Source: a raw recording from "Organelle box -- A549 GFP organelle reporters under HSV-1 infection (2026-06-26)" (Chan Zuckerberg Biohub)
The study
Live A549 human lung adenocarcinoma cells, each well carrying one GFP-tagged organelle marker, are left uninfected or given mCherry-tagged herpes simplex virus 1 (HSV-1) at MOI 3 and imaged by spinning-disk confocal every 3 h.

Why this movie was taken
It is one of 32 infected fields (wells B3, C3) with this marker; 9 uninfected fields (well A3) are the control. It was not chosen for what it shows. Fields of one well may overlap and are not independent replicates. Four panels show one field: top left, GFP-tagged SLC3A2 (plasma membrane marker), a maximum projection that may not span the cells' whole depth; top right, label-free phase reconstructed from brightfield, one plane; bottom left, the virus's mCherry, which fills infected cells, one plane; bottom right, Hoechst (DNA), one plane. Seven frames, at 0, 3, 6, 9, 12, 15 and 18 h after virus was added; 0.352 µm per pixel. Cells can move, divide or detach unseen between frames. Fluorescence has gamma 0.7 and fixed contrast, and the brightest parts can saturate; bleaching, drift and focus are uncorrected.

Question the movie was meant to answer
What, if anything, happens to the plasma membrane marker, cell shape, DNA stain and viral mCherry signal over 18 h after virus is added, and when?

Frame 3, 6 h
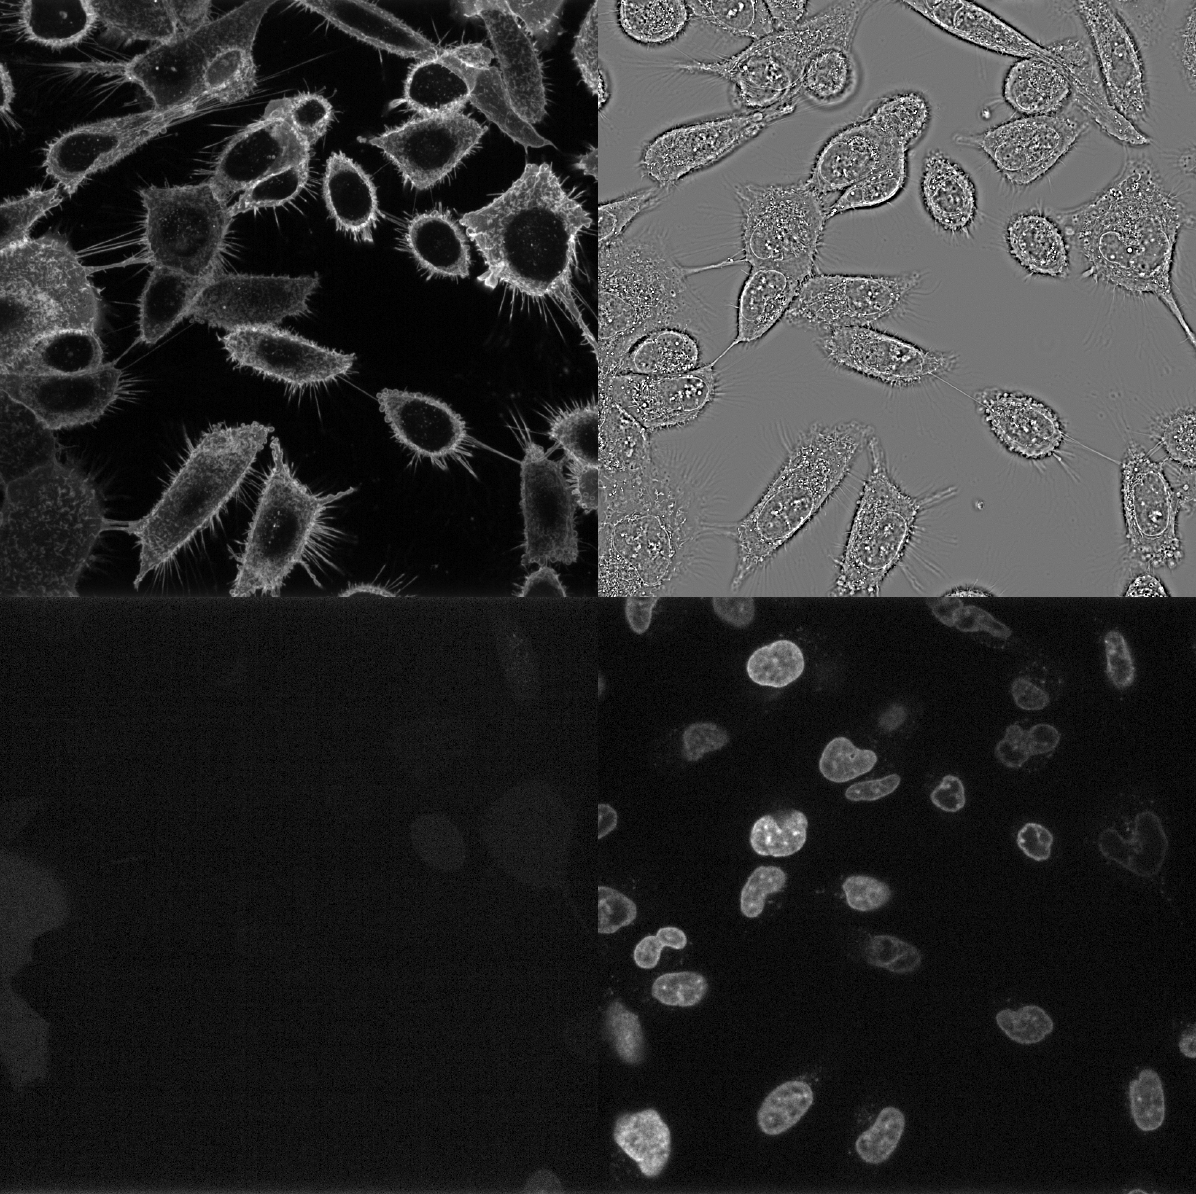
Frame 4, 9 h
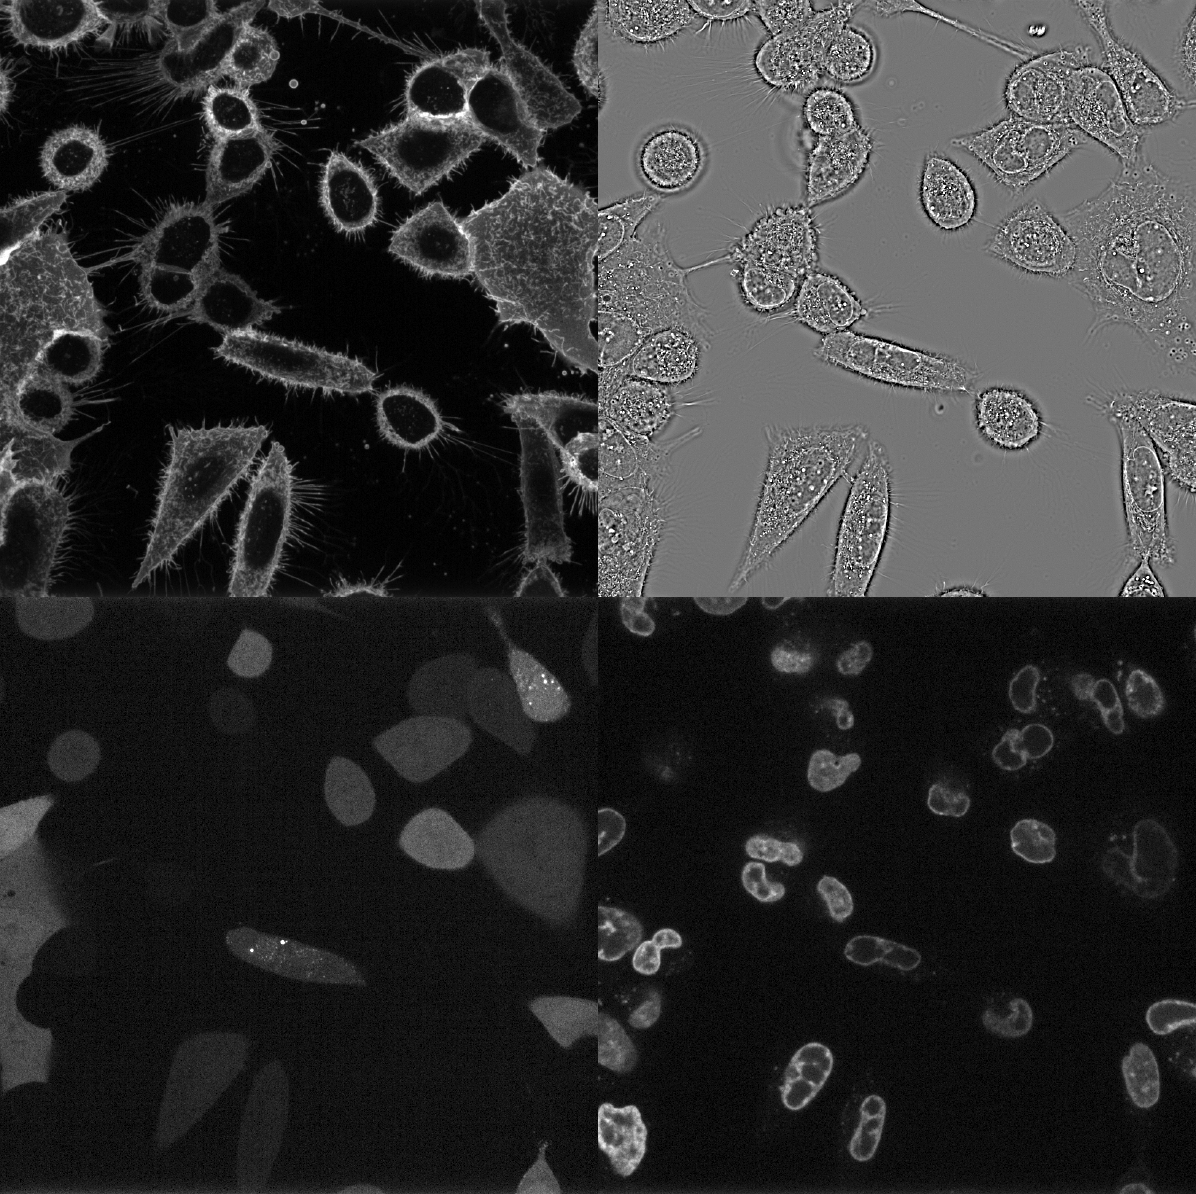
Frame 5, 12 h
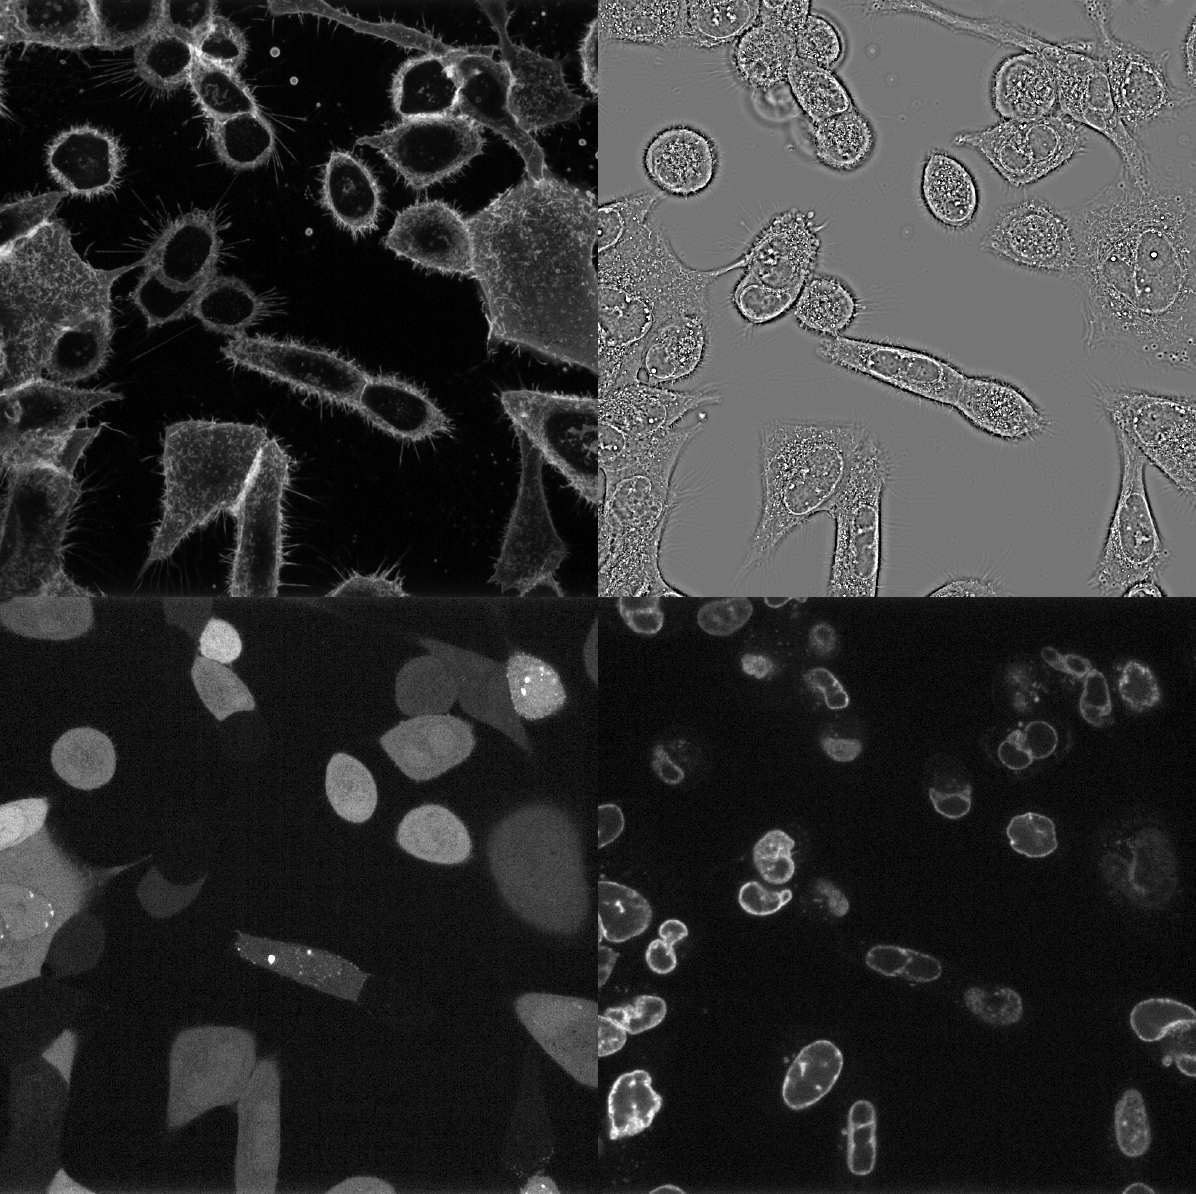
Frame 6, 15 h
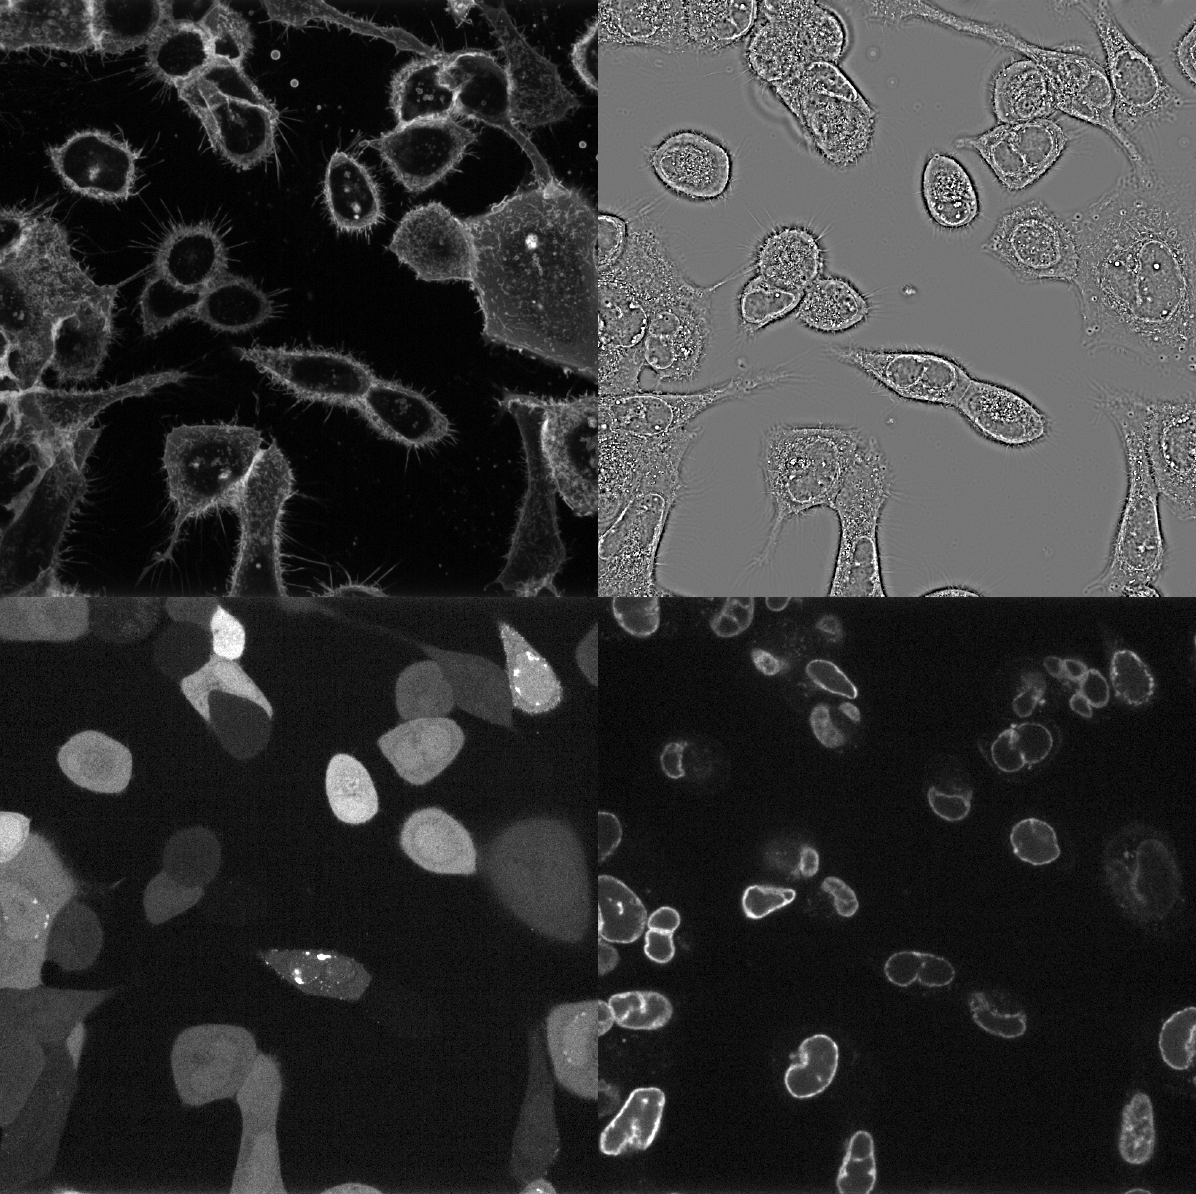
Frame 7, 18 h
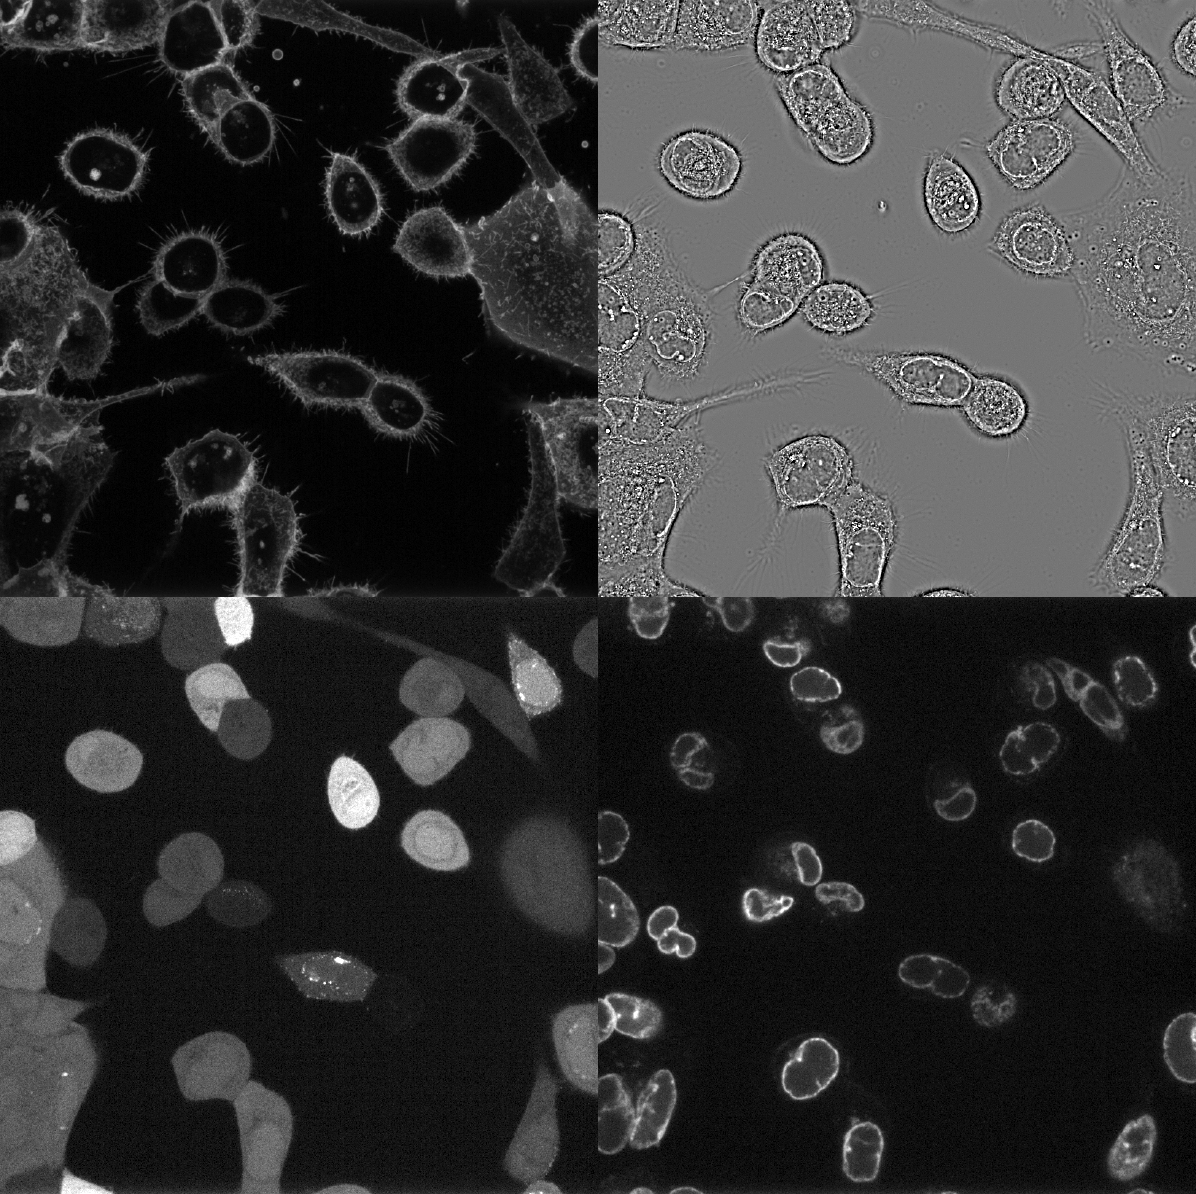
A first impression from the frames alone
Large SLC3A2 bodies appear late and in one cell end as a single compact spot. Seen: small SLC3A2 bodies in the oval cell at 12 h are larger and brighter at 15 h. The rounded upper-left cell goes from an irregular cluster at 15 h to one compact round spot at 18 h. The broad lower cell keeps several bodies. Meanwhile borders and spikes dim. Established: HSV-1 acquires envelope from endocytic or trans-Golgi-derived membranes and remodels secretory compartments. Inference: an amino acid transporter chaperone may be retained or internalised into a juxtanuclear assembly or degradative compartment. Fewer, larger bodies suggest fusion, but 3 h gaps and focus leave this unproven, and some uninfected cells have dimmer clusters.

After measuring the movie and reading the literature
Surface protein in internal bodies; one compacts late
In some herpes-infected lung cells a normally surface-bound protein is seen in internal, often ring-shaped bodies, and in one of four cells followed an irregular patch became one round spot, but the controls are too sparse to say that infection causes it.

The tests that would settle this finding cannot be run here: z-stacks, organelle markers, uptake of surface-labelled protein, and a fair number of rounded uninfected cells. Two controls gave 13 visible interiors, 0 of 4 with a large body at 18 h; with a rate of 13/68 in infected cells, that is unremarkable. Dependence on infection is therefore not shown.

SLC3A2 carries amino acid transporters to the plasma membrane. In the main movie it is also seen in internal bodies, many of them rings. The first reader saw real structures. In the rounded cell an irregular patch at 15 h becomes one round spot at 18 h, with 23% less area and 18% more summed signal. This is 1 of 4 named cells. Followed bodies in the other three dim from 15 to 18 h, and the flat-cell body was saturated at its peak. In C_3_10 the cell with the brightest body ends irregular, not compact.

Bodies do not first appear late. At contrast above 20, any body was found in 17 of 35 interiors at 3 h and 22 of 68 at 18 h. What rises is large bodies, and only in well C3: 1 of 71 interiors at 6 and 9 h, 10 of 31 at 18 h. In well B3 there is no rise (8 of 84, then 3 of 37), and B3_4 holds a similar compact body at 0 h. Interiors are resampled cells and the two C3 fields are one well, so the pooled p values overstate the evidence.

GFP dims over 0-18 h by 28-37% in four infected fields and 2-8% in two controls. After 6 h the fall in C_3_10 (11%) is no greater than in the controls (9-12%), and foreground area changes with rounding.

The projection could have produced part of this. GFP is a maximum projection over an incomplete depth: rounding exposes interiors, drift changes which bodies are included, and bodies at different depths can look merged. Summed signal in such a projection is not a strict amount, and gamma was undone only approximately. In C3, interiors already visible at 6-9 h argue against visibility alone.

The likeliest reading is SLC3A2 in vesicles, endosomal, lysosomal or assembly-related. Its identity, its source, fusion and the role of the virus are untested. No paper accompanies the record. The nearest paper opened, PMC7948757, describes endosomes and lysosomes gathering and later dispersing in HSV-1 infection. The new part is the cargo and one compacting cell; a recalled report on CD98 and nuclear egress could not be checked. Interest is low to modest.

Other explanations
1. Ordinary endosomes or vacuoles, independent of infection. For: large-body rate 41/410 interiors in infected fields over all times against 1/13 in controls, no detectable difference (the control hit looks like a surface ruffle); a small cluster in a control at 18 h; a compact body at 0 h in B3_4. Against: late rise in C3. About 25%.
2. Visibility and projection: rounding or drift brings the interior, or another depth, into the projected slab. For: early interiors are covered by surface label; broad cell hidden at 12 h; followed bodies brighten and dim. Against: 71 C3 interiors were already visible at 6+9 h with only 1 large body. Could explain the onset in single cells and the apparent merger; 15% as the whole account.
3. Folds, overlapping cells or attached debris. For: floating GFP rings, filamentous hits, flat-cell spot with no depth information. Against: central bodies in isolated cells over several frames. About 5% for the rounded and oval cells, higher for the flat cell.
4. General stress or dying-cell membrane clearance: compatible with the best explanation and not separable; no other stress control.
5. Saturation affects the flat-cell body at 15 h. Bleaching alone does not explain the 0-18 h dimming in controls, but the C3_10 fall after 6 h is within the control range.

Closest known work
Nearest: PMC7948757 (opened, passages). HSV-1 in HFF cells: early endosomes and lysosomes gather at a juxtanuclear gC-rich compartment, Golgi compacts then fragments, late cells round up. Same: endosomal remodelling and rounding. Different: no SLC3A2; late stage is dispersal. Left as new: the SLC3A2 cargo, and one cell's compact spot.
PMC9262197 (opened, passages): juxtanuclear vesicles increase and mean width decreases; no cargo marker.
PMC8262985 (opened, passages): envelope from recycling endocytic membranes; viral glycoproteins and transferrin receptor.
PMC11265375 (opened, passages): gE retrieved from the surface to one assembly compartment in neuronal cells; epithelial sites described as dispersed.
PMC7539533 (opened, passages): surface proteomics at 6 h; the SLC3A2 search returned no such passage; tables not searched.
PMC5472190 (opened): no match for CD98 or integrin.
Recalled, not opened: CD98 heavy chain at the nuclear membrane in HSV-1 nuclear egress; a lead that limits any novelty claim (not found; searches ran out).

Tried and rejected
First interior segmentation mislabelled gaps and membranes; the second counted rim as body, and rim-touching bodies were then excluded. Fixed ellipses include rim, so only the separate body entries are used; the oval cell's 18 h peak given earlier as 85 was a rim entry and is corrected to 49. mCherry and Hoechst ratios are single-plane and uninformative. The earlier claim that 6-9 h interiors settle the visibility rival is narrowed to well C3. Four control movies were not opened because of the five-movie limit.

